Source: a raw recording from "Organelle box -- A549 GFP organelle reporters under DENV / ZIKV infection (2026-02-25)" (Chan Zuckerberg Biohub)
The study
Live A549 human lung adenocarcinoma cells, each well carrying one GFP-tagged organelle marker (EDC4, MAP1LC3B, NCLN, ATP1B3 or GOLGA2), were imaged in 3D every 6 h on a spinning-disk confocal, in two uninfected wells, one Dengue-infected and one Zika-infected well.

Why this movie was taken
It is one of 9 Zika fields (well D4) with the ATP1B3 marker, part of a systematic collection; it was not chosen for what it shows. Left panel: GFP-tagged ATP1B3, a plasma membrane marker, as the archive's maximum projection, which may not span the whole cell depth; gamma 0.7, fixed contrast, brightest parts can saturate. Right panel: the same field in label-free phase, one plane, reconstructed from brightfield. Scale 0.352 µm per pixel. Only 4 frames, at 0, 6, 12 and 18 h after the first. Virus was added a few hours before filming; exact time and dose are not given. No channel reports which cells are infected. Cells can move, divide or detach unseen between frames. Bleaching, drift and focus are not corrected. Fields of one well may overlap and are not independent replicates.

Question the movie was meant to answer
In a well given Zika virus, do the ATP1B3 signal and the cells' shape, number and attachment change or stay the same over 18 h, and how does this compare with uninfected and Dengue fields?

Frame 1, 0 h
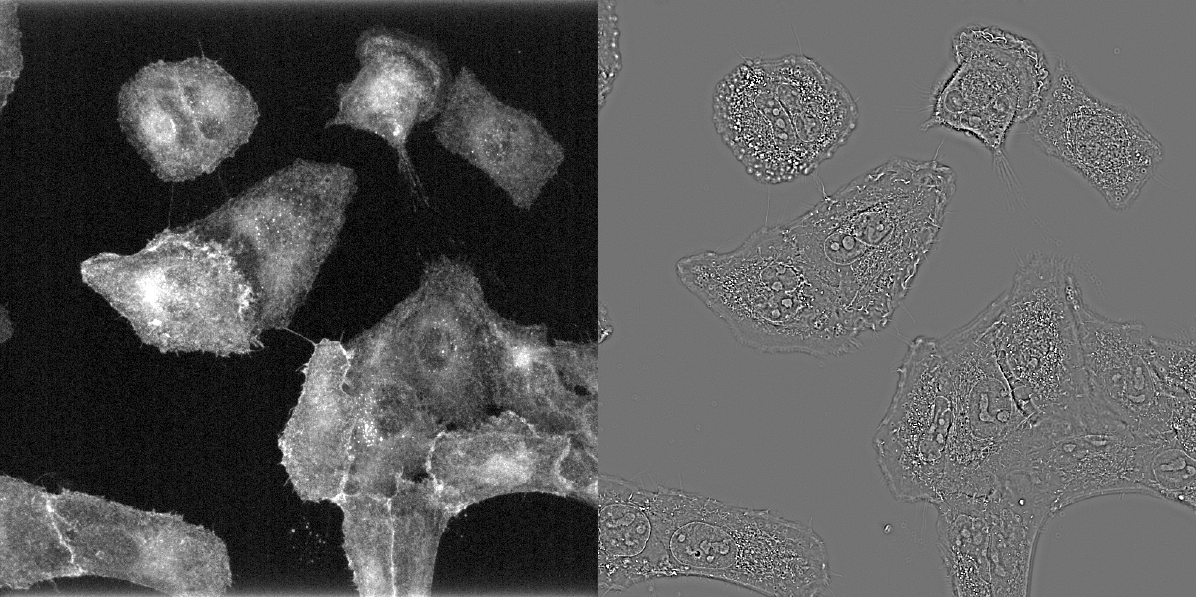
These A549 cells are lung epithelial-like tumour cells, and they carry GFP on ATP1B3, the β3 subunit of the Na⁺/K⁺-ATPase. In other work, β subunits pair with the catalytic α subunit in the ER and help the pump mature and reach the cell surface, where it exports three Na⁺ for two K⁺ and so sustains membrane potential and cell volume. Zika virus enters by endocytosis and replicates on remodelled ER, so infection could disturb pump delivery, adhesion or survival. The movie asks whether any of that shows over 18 h.

At this point the cells look viable and well attached. They spread in small islands, with intact nuclei and clear nucleoli in phase. ATP1B3 outlines cell borders, contacts, spiky edges and thin membrane tethers between neighbours, so much of it has reached the surface; the perinuclear glow and puncta are probably secretory or endosomal pools, though the projection also adds overlying membrane. Brightness differs between adjacent cells, probably from unequal expression or cell thickness. One cell has a broad ruffled front and trailing retraction fibres, suggesting migration. A compact rounded pair shares an ATP1B3-lined seam, perhaps recent sisters. None of this identifies infected cells, and virus was already present, so this is not a pre-infection baseline.

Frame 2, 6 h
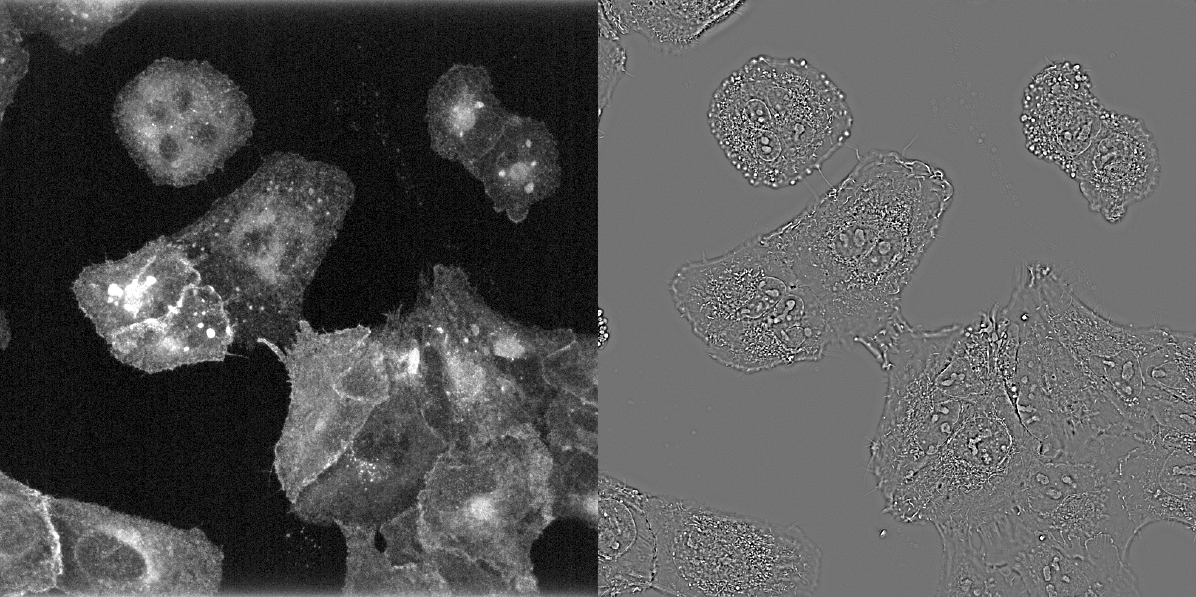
Several cells now hold ATP1B3 in large, rounded intracellular bodies, up to about 4 µm across, that were absent or much smaller at 0 h. They are strongest in the bright cells of the central group, and also appear in their dimmer neighbour, the upper pair and the main island. These are probably swollen endosomes or lysosomes collecting internalised pump, although held-up secretory cargo is possible. Surface ATP1B3 still lines many borders, so delivery has not failed outright. At the same hour another field of this Zika well holds similar bodies, while three uninfected fields and one Dengue field show none as large and bright, so imaging stress or normal turnover alone is a weaker explanation; Zika-altered trafficking is possible but not shown, because infected cells are unmarked.

The cells remain attached and motile. The formerly ruffled cell has probably moved against its neighbour, losing its broad front and leaving faint ATP1B3-positive specks along its former tail. The central group now touches the main island, where a thin tether had linked them. A new ATP1B3 seam crosses the bright central cell, and a nucleus lies on each side of it in phase, which favours an unseen division, though overlap is possible. The compact pair's seam has faded while several nuclei remain, perhaps through overlap, fusion or failed cytokinesis.

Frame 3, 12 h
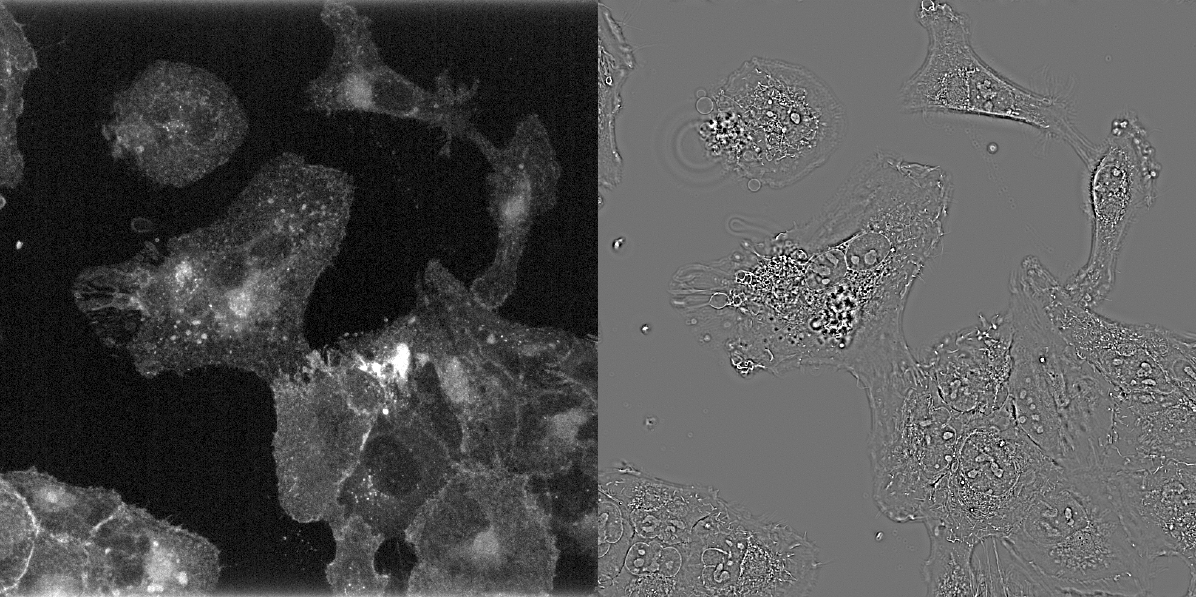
In the central group the bright cells have probably died, and their dim neighbour has spread over their place. The brightest cells' ATP1B3-lined borders and largest intracellular bodies have gone. Two coarse, refractile granular masses, each with an ATP1B3 patch, lie where those cells were, with blebs, a separate membrane-bounded vesicle and retraction fibres along the outer edge. Only the dim cell's own two nuclei can be made out in the sheet, where four lay before. That argues against fusion with the bright cells, although nuclei could be hidden under the granules. In other cells, Zika can cause vacuolation and death (PMC7697661), but nothing here shows that these cells were infected.

ATP1B3 also fades in cells that look healthy. A flat cell at the edge of the main island and the former compact pair each lose about half their signal, while the large cell at the outer end of the lower-left island keeps all of its own. Uniform bleaching therefore cannot explain the loss; reduced synthesis, faster degradation or flattening could. The pair remains seamless and has gained a granular, blebbing mass at one side.

The lower-left island now has extra ATP1B3 seams and nuclei where one cell lay, so cells there have divided or moved in. The upper pair has probably separated into two elongated, spreading cells linked by a thin process, one touching the main island. That island remains attached, and a bright ATP1B3 patch beside one of its nuclei has grown.

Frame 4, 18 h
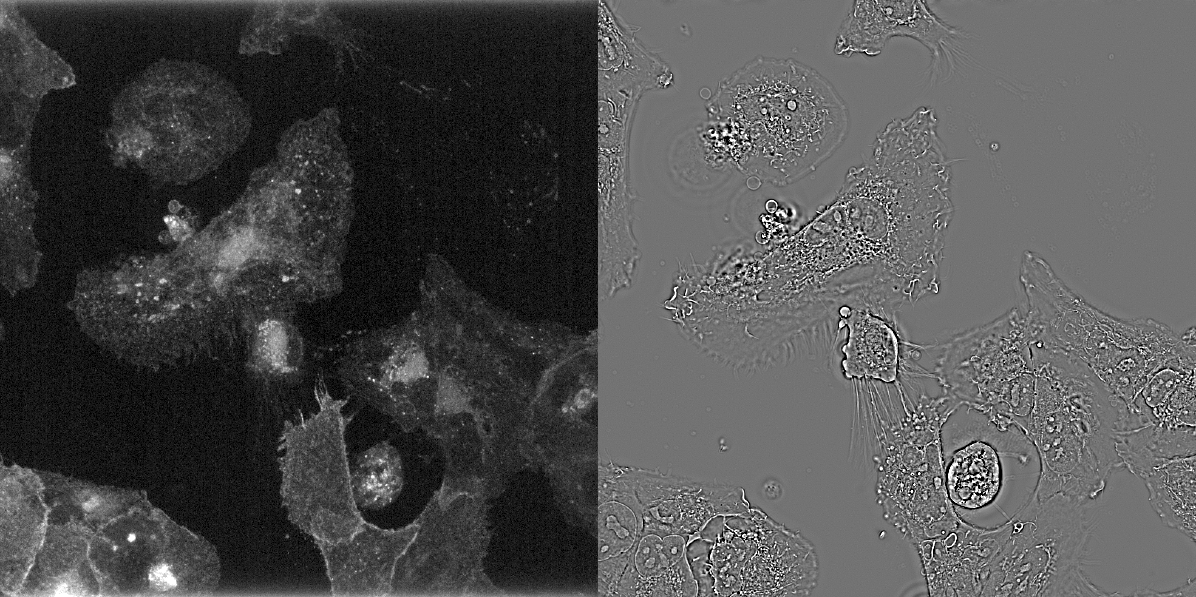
The main island is losing cohesion as individual cells contract out of it. A dim, flat cell inside it has probably become the compact, granular body, about 19 µm wide, now sitting in a gap lined by neighbours' ATP1B3-positive edges. Its scattered internal ATP1B3 and coarse phase texture favour a dying cell, though mitotic rounding is possible. A second small cell is shrinking where the island met the central group, held by long retraction fibres and carrying its ATP1B3 mostly inside. The bridge between the two groups is gone. The bright patch beside a nucleus in the island has dimmed to a granular cluster, so that cell still holds much of its ATP1B3 inside.

In the central group, the dim survivor remains attached and spread, with its two nuclei still visible. The coarse granules have moved off most of it: one blebbed, ATP1B3-positive cluster lies beside it and other granules sit at its far end, as expected if they are remains of the dead bright cells being shed. The compact pair keeps its shape and granular mass. Of the upper pair, one has moved toward the field edge and the other has left or detached, leaving ATP1B3-positive specks in its old footprint.

Survivors keep some surface ATP1B3, but most are dimmer again. Uninfected fields keep a nearly steady signal and gain cell cover over the same hours, whereas another Zika field and a Dengue field also fade. The fading therefore goes with the infected wells, although one well per virus cannot prove that virus is the cause.

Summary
Attached A549 cells deliver the Na⁺/K⁺-ATPase, with its β3 subunit ATP1B3, to the plasma membrane, and recycle or degrade part of it. At 0 h, ATP1B3 marked borders, tethers and a ruffled migrating front, alongside an internal pool. By 6 h, several cells held ATP1B3 in large rounded bodies, probably endosomal or lysosomal, while many borders kept it. The bright central cell had probably divided, and the compact pair lost its seam.

By 12 h, the bright central cells had probably died, leaving refractile granular masses over their dim, two-nucleated neighbour, which spread into their place. ATP1B3 had roughly halved in some cells that stayed flat. The lower-left island had gained cells by division or entry.

By 18 h, the central survivor was still spread, with granular remains beside it. One upper cell was gone. The main island had opened around a compact granular cell, and a second small cell was contracting. The lower-left island stayed attached, with ATP1B3 at its borders.

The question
Partly. In this field ATP1B3 shifts from borders and diffuse perinuclear signal (0 h) to include large internal bodies (6 h), and its median level over the cells falls by about 60% by 18 h. Some cells bleb, round or contract, but cell cover stays near half the field; cell number is unclear because cells cross the edges, divide or die unseen. In three uninfected fields from two wells, median ATP1B3 changes by about 10% or less, and cover rises to about 75–85%. Another Zika field and one Dengue field dim by about 45–50% yet gain cover, and contain refractile, rounded cells late on. Steady signal in the uninfected fields and in one cell here makes bleaching alone unlikely. Dimming is therefore shared by both infected wells; large bodies at 6 h appeared in both Zika fields, but not in the uninfected fields or the one Dengue field; poor growth of cover is specific to this field. With one well per virus, few fields, unmarked infection and no pre-virus frame, Zika is a plausible cause, not a demonstrated one.

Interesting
1. ATP1B3 fades in infected wells but not in uninfected ones. In A549 cells, Zika activates the unfolded protein response from about 16 h and shuts down host translation late in infection (PMC8265652), so pump supply might fall; faster degradation or cell thinning could also do this. Confidence is high in the dimming, low in the cause. Measure surface and total ATP1B3 and new protein synthesis, with Zika envelope stained in the same cells.

2. Large ATP1B3 bodies formed by 6 h, and others appeared in the lower-left island at 12 and 18 h. They could be swollen lysosomes holding internalised pump, or stalled secretory cargo. Confidence is high that they exist, low on their identity. Co-label LAMP1, EEA1 and Golgi, and pulse-label surface ATP1B3, in infected and uninfected cells.

3. Cells may be dying beside survivors that fill their space or draw back from them: refractile remains lie by the central survivor, and at 18 h a compact cell sits in a smooth, rounded gap. Early Zika killing is uncertain, since cover of wild-type A549 cells was unaffected six days after a low dose (PMC7349056). Confidence is moderate for death in the central group, low for the compact cell, which could be in mitosis. Full z-stacks every few minutes with DNA, caspase-3 and viral antigen labels would separate these.

